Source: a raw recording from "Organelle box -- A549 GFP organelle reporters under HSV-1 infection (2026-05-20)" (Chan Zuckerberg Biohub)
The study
Live human lung adenocarcinoma cells (A549), each well carrying one GFP-tagged organelle marker, were left uninfected or infected with mCherry-tagged herpes simplex virus 1 (HSV-1) at MOI 3 and imaged on a spinning-disk confocal.

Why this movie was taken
It is one of 16 infected fields (well C2) with the MAP4 marker; 9 uninfected fields (well D2) are the control. The collection records organelle reporters over time with and without virus; this field was not chosen for what it shows. Four panels of one field: top left, GFP-MAP4 (microtubules), a maximum projection that may not span the cells' whole depth; top right, label-free phase, one plane; bottom left, the virus's mCherry, which fills infected cells, one plane; bottom right, Hoechst (DNA), one plane. Only 8 frames, at 0, 3, 6, 9, 12, 15, 18 and 21 h after virus was added; cells can move, divide or detach unseen between frames. 0.349 µm per pixel. Contrast is fixed, fluorescence is shown with gamma 0.7, and the brightest parts can saturate. Bleaching, drift and focus are not corrected. Fields of one well may overlap and are not independent replicates.

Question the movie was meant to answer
Do the microtubule reporter, cell shape, nuclear DNA and viral mCherry signal change over 21 h after virus is added, and if so when and in which cells?

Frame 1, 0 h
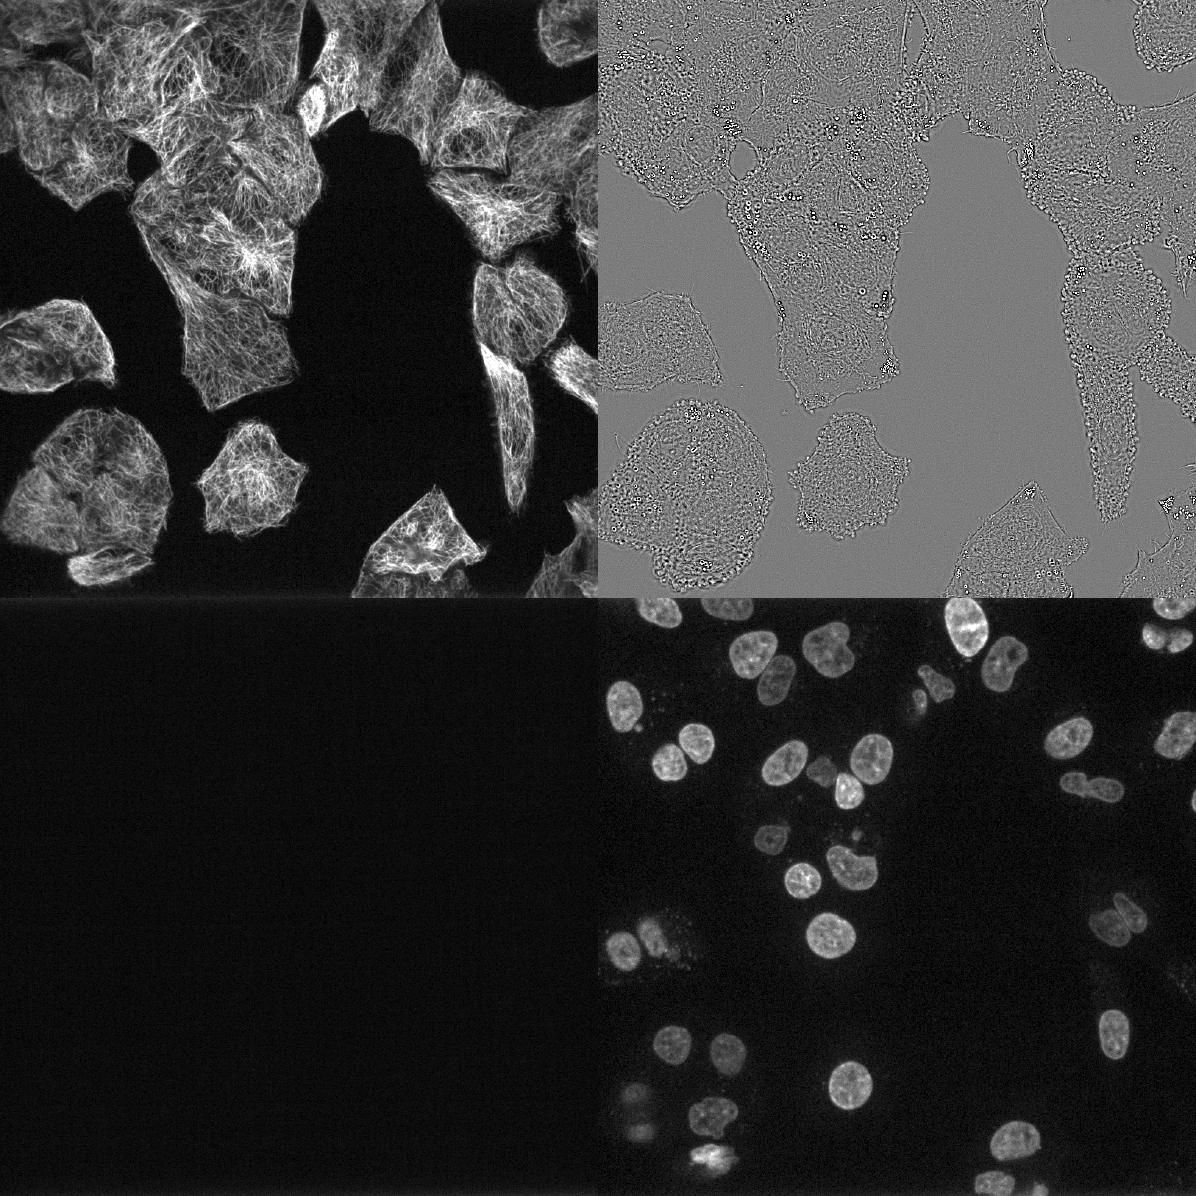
These A549 lung epithelial cells grow as flat, adherent islands with a few loners, and each cell is held in shape and supplied by its microtubules. MAP4 binds along the sides of microtubules and helps stabilise them, so the GFP reporter reads out the polymer network rather than tubulin itself. In other work, incoming HSV-1 capsids ride dynein along these tracks to the nucleus, where the viral DNA is transcribed and replicated. Later in infection, host chromatin is often pushed to the nuclear rim, microtubules are reorganised and cells round up. The experiment asks whether and when that sequence appears here; mCherry should report viral gene expression cell by cell.

At 0 h the cells look uninfected. MAP4 decorates dense, fine filaments that reach the cell edges, crisscrossing in broad cells, converging on a bright focus in some and running lengthwise in the slender one. Phase shows well-spread cells with intact borders. Most nuclei are smooth ovals with textured chromatin and darker gaps, probably nucleoli. A few are already lobed, paired or fragment-like, so such shapes later cannot automatically be blamed on virus. No cell shows mCherry above background, as expected before viral proteins are made; this does not exclude virions already bound or entering.

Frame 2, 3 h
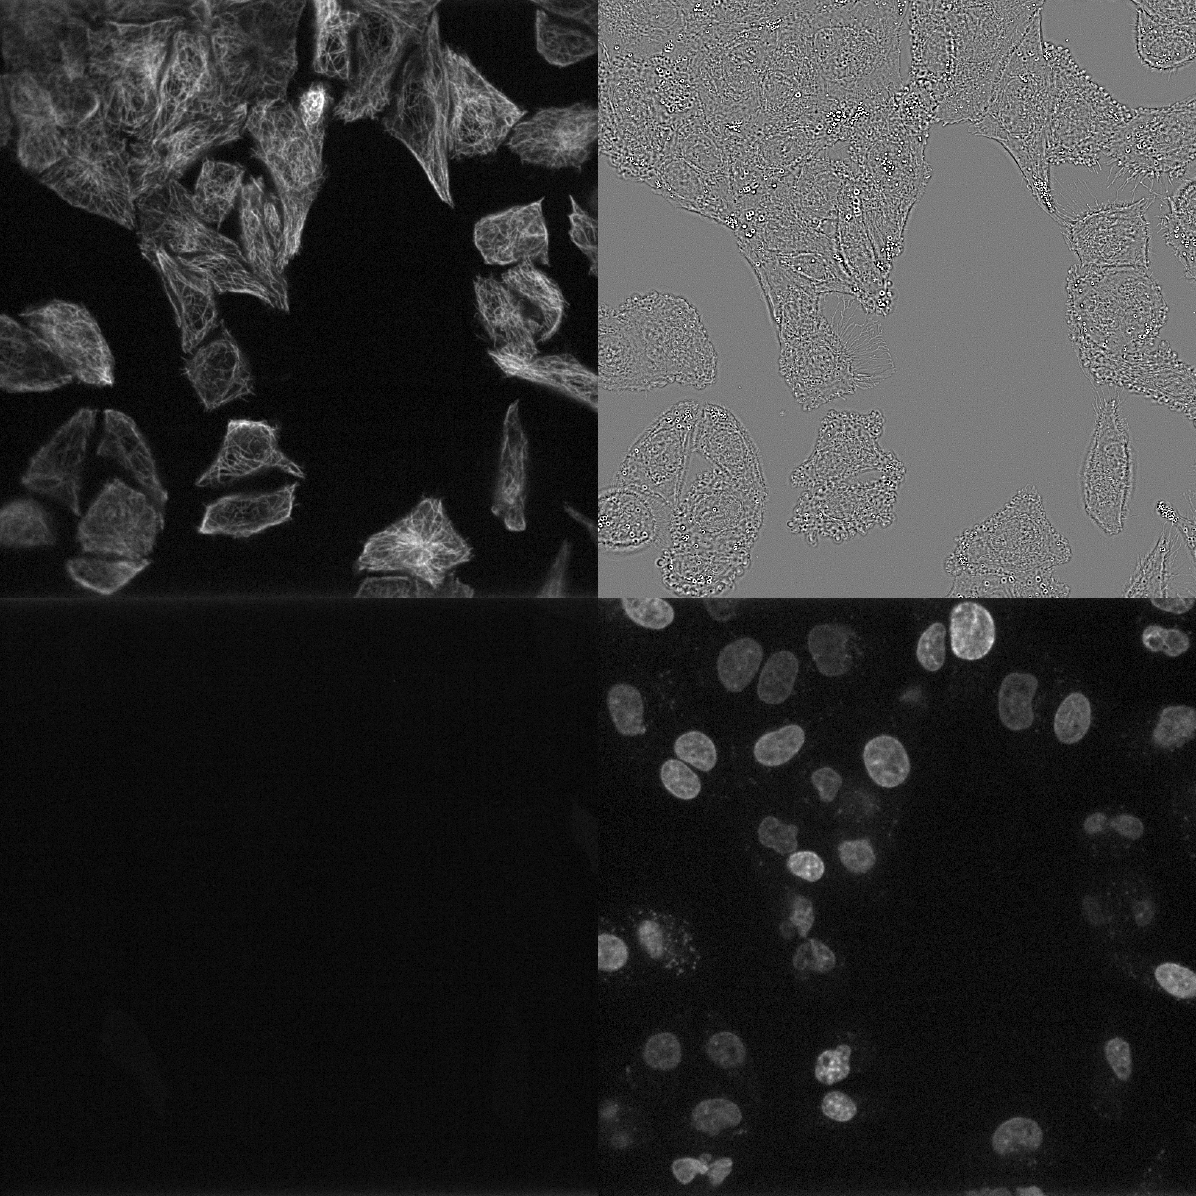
The cells are still running their ordinary programmes while the first viral gene product probably begins to accumulate. mCherry is barely above background in three cells: one in the rounded lower-left cluster, the isolated slender cell and one at the right edge. The others may be infected but below detection.

The solitary star-shaped cell has probably gone through nuclear division. Its single nucleus is replaced by two smaller ones in two MAP4-filled bodies, with mitosis falling between frames. Phase still shows the bodies broadly joined beside one open gap, so cytokinesis may not be complete. The cell at the island's lower tip probably divided too, though migration could also explain the pair there. Retraction fibres beside that tip show that a cell edge has pulled back, and gaps have opened within the lower-left cluster, including beside its faintly mCherry-positive cell.

Microtubules remain filamentous and reach cell edges, with clearer nucleus-encircling arrays in some cells, probably the new daughters. MAP4 is dimmer broadly, so bleaching or focus could contribute. Chromatin shows no consistent displacement to the nuclear rim. Uninfected islands also show gaps at this time, so these shape changes cannot yet be assigned to virus.

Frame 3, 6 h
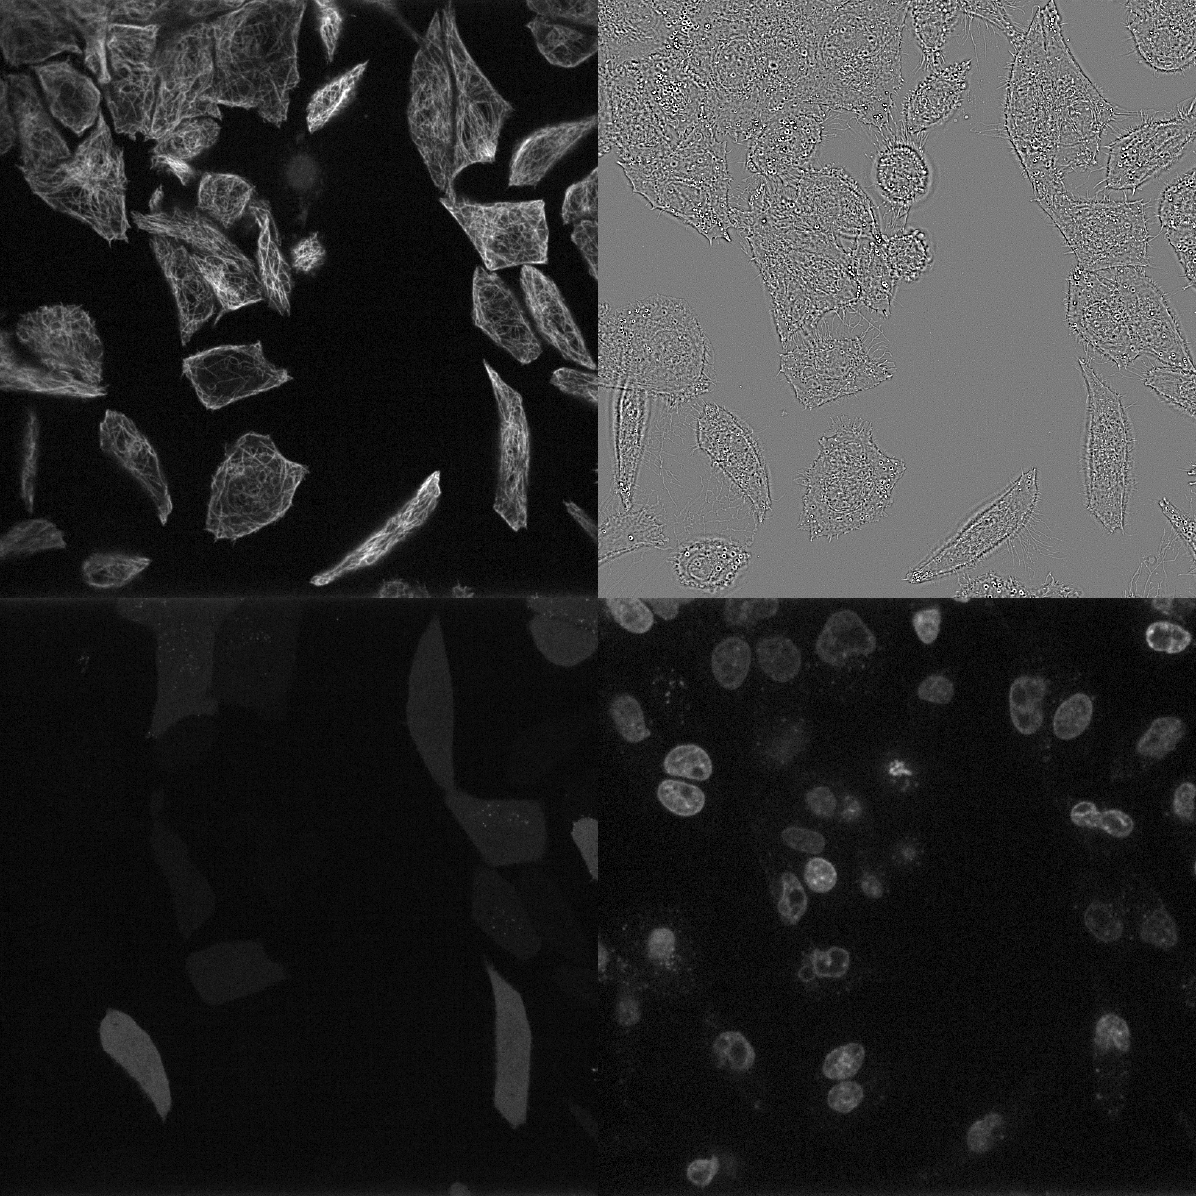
Viral gene expression is now rising unevenly: mCherry is strongest in the isolated slender cell, the elongated cell left by the dispersed lower-left cluster and one right-edge cell, the three that were faint at 3 h. Many others are dimmer, probably from differences in viral dose or start time. Small mCherry puncta already appear in some dim broad cells of the island and right-hand chain.

Chromatin is thinning centrally in several mCherry-positive nuclei, leaving rims or dark pockets. Growing viral replication compartments probably displace it, though rim-bright nuclei also occur where mCherry is scarcely detectable. Hoechst signal has fallen to about half its 0 h level, more than in uninfected fields.

Cells are losing contact and narrowing, leaving retraction fibres. One formerly broad cell is now a spindle without detectable mCherry, so this shape change need not follow reporter expression. MAP4 filaments persist; one positive cell has a sparse centre and edge-aligned filaments. One ball-shaped cell with compact, irregular DNA and diffuse GFP resembles dividing uninfected cells, though it could be dying; a second rounded cell near it is blebbing.

The star-shaped cell's two nuclei now share one outline, so cytokinesis probably failed, or its daughters fused.

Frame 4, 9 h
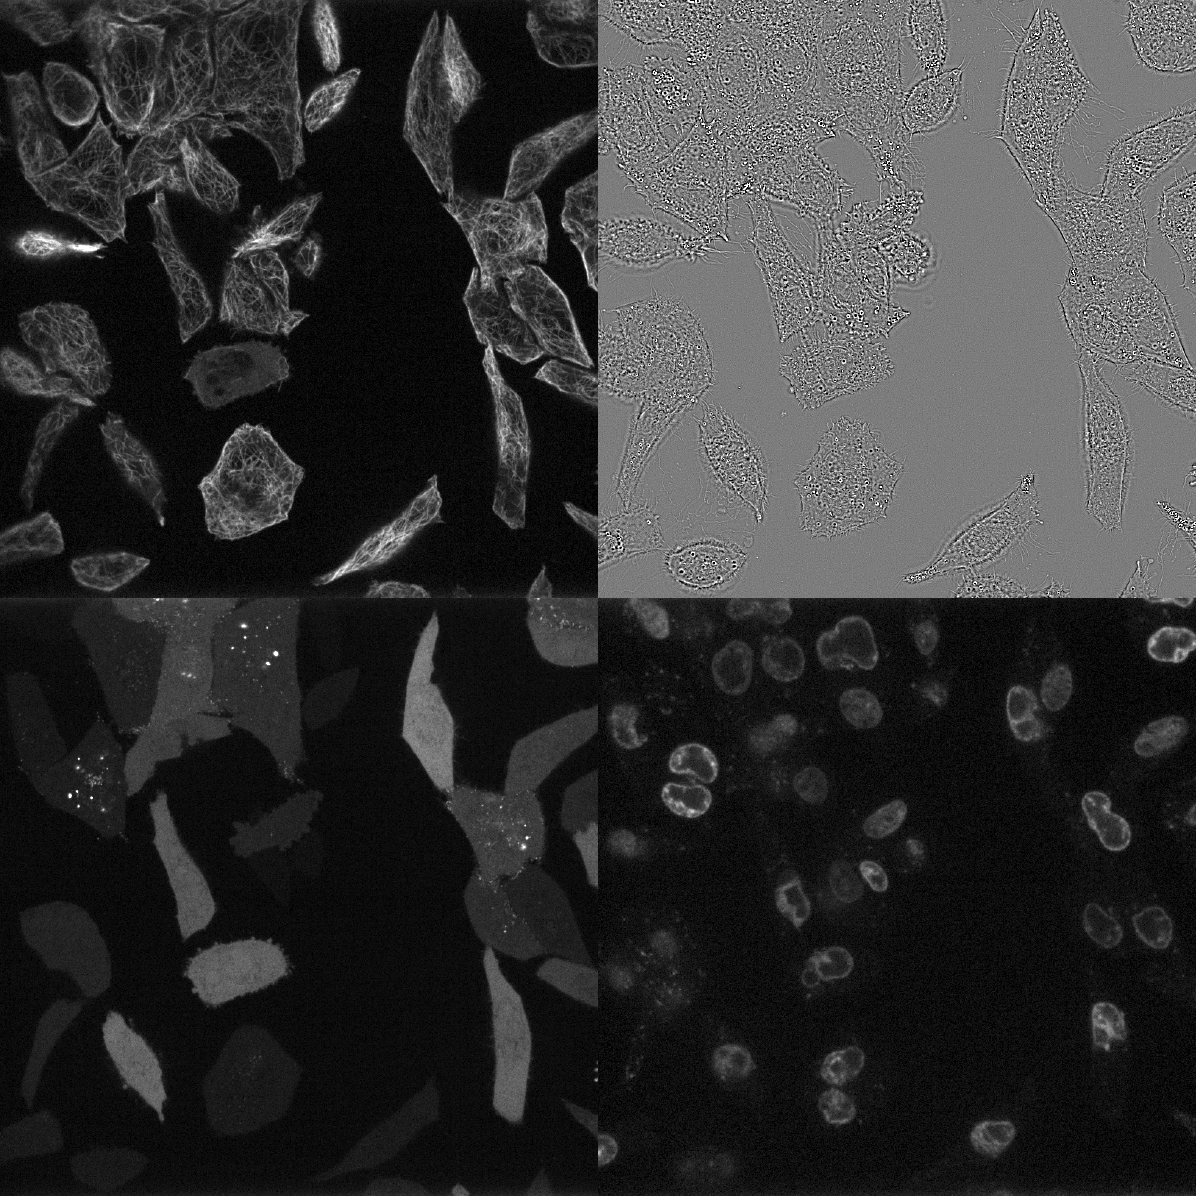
Viral gene expression has now spread to most cells and climbs steeply where it started earlier. The rectangular cell below the island and the spindle above it have caught up with the 6 h leaders, and the spindle that lacked mCherry is faintly positive, so its narrowing may have followed infection after all.

The rectangular cell has lost nearly all its MAP4 filaments within one interval; only short pieces remain, mostly at its edge. Its GFP is now diffuse, so its microtubules depolymerised or MAP4 came off them, perhaps through phosphorylation. In other infected cells, the viral protein ICP0 disperses microtubules (PMC2882321). This cell stays spread, with small protrusions along its edge. Other equally mCherry-rich cells keep filaments, so reporter level alone does not predict this loss.

Bright mCherry puncta appear mainly in broad cells with moderate diffuse signal, some along cell borders. They could be virus-containing vesicles, aggregates or lysosomes.

DNA rims around dim interiors are now prominent in many nuclei, including the island's paired nuclei, consistent with growing replication compartments. A small spindle without detectable mCherry has appeared below the island, probably by migration. The rounded cell with compact DNA is gone from its place; its fate is unseen.

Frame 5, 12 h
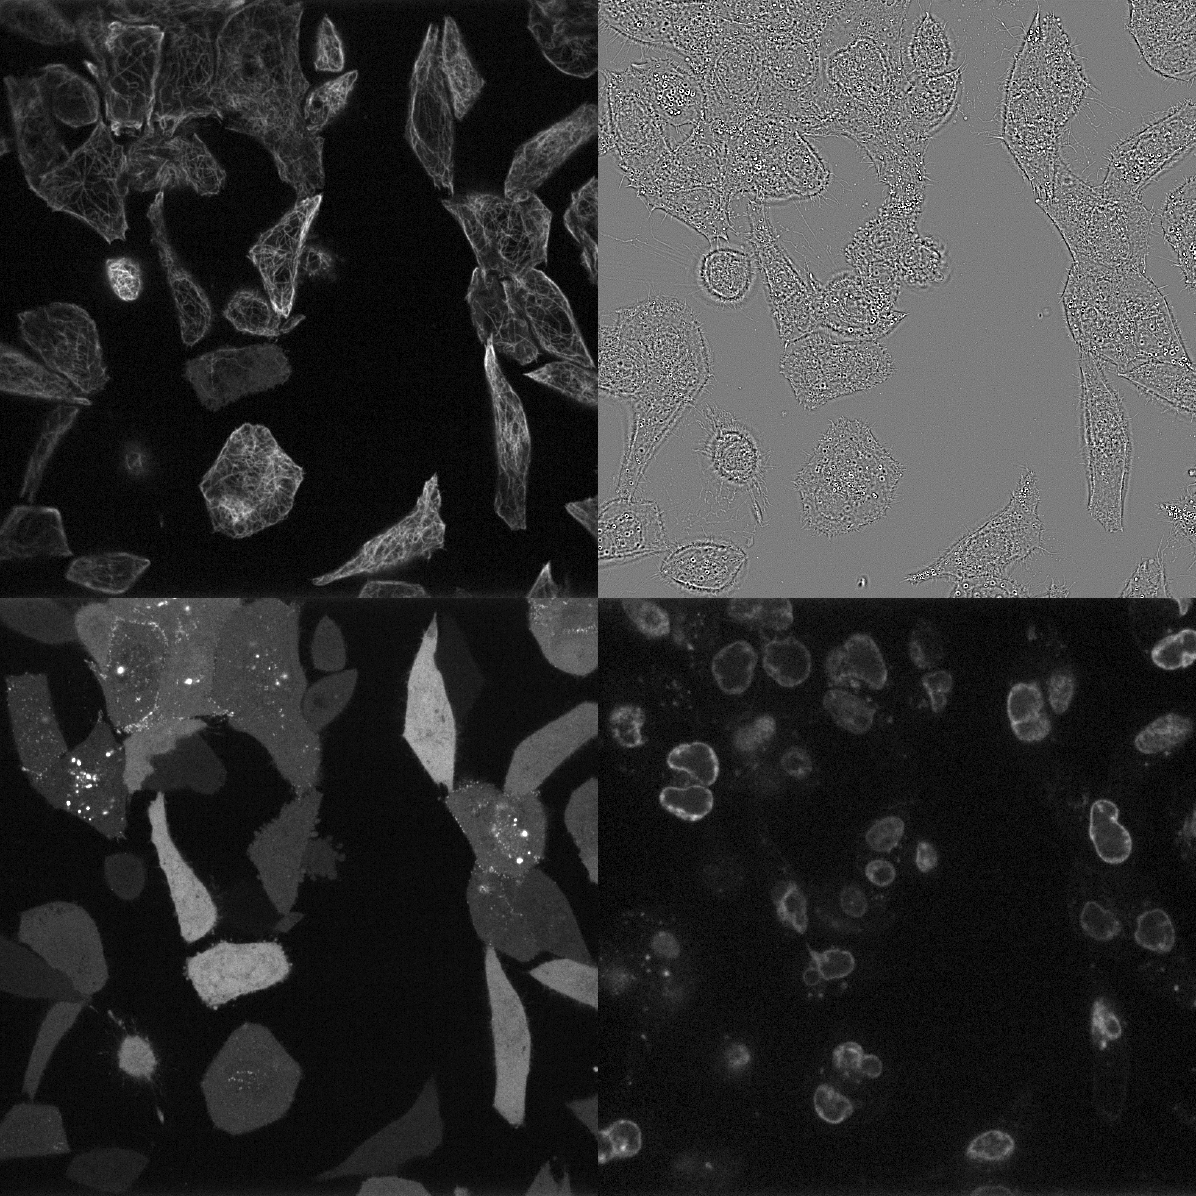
Infected cells are now beginning to lose their grip on the substrate, but not in order of viral load. The elongated mCherry-rich cell from the dispersed lower-left cluster has collapsed into a ball tethered by retraction fibres, with only a dim MAP4 remnant. The small spindle below the island also rounded, yet its mCherry is faint and its MAP4 remains a compact mesh; with little DNA in the focal plane, mitotic entry cannot be excluded. Other mCherry-rich slender cells stay spread with filaments.

The rectangular cell shows a few isolated long filaments, but its GFP is still almost entirely diffuse, so the network has not been rebuilt. A moderately positive cell in the right-hand chain is now thinning its network too, leaving scattered filaments over a diffuse haze.

mCherry puncta multiply in the broad cells and now trace one island cell's border. Viral particles or envelope proteins sent to contacts could explain this; in other work, HSV-1 spreads there.

The island's paired nuclei and one in the right-hand chain look emptier, with DNA confined to a rim, consistent with expanding replication compartments. The polygonal cell's nuclei have become lobed, perhaps from nuclear deformation.

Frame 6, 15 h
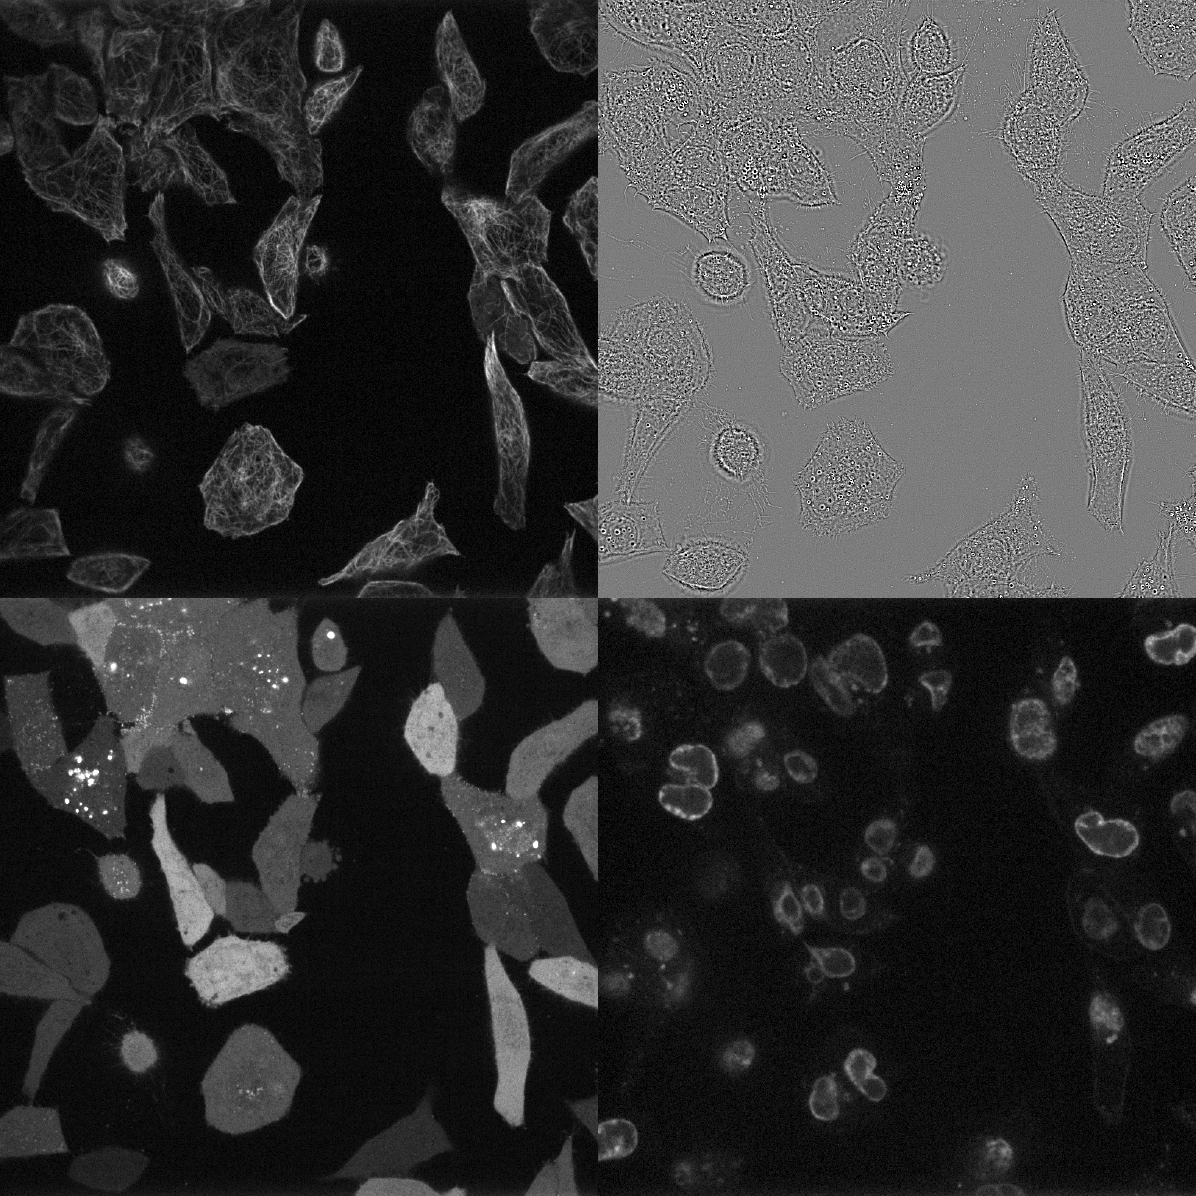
Infection is reaching the late responders while another heavily loaded cell fails to hold its shape. The mCherry-rich spindle at the top of the right-hand chain has shortened into an ovoid, its long MAP4 bundles replaced by a dimmer, fuzzy mesh, so contraction and microtubule rearrangement happened within the same interval. Its once-faint neighbour has brightened yet keeps lengthwise filaments.

Between the spindle above the rectangular cell and the island's spindle, cells that barely showed mCherry at 12 h are now clearly positive, probably from later or lower-dose infection.

The small rounded cell below the island has gained mCherry and puncta without dividing, which makes virus-induced rounding more likely than mitosis. The collapsed ball is still tethered, so rounding need not mean prompt detachment.

The rectangular cell still has only a few long, curved filaments in diffuse GFP; these may be surviving or newly grown microtubules, but the network has not recovered. The moderately positive chain cell is following it: two large parts of that cell are now smooth and diffuse, crossed by only a few filaments. Its mCherry is about a quarter of the rectangular cell's, so this loss needs no high reporter level. Rim-bright, hollow nuclei persist, consistent with sustained chromatin displacement.

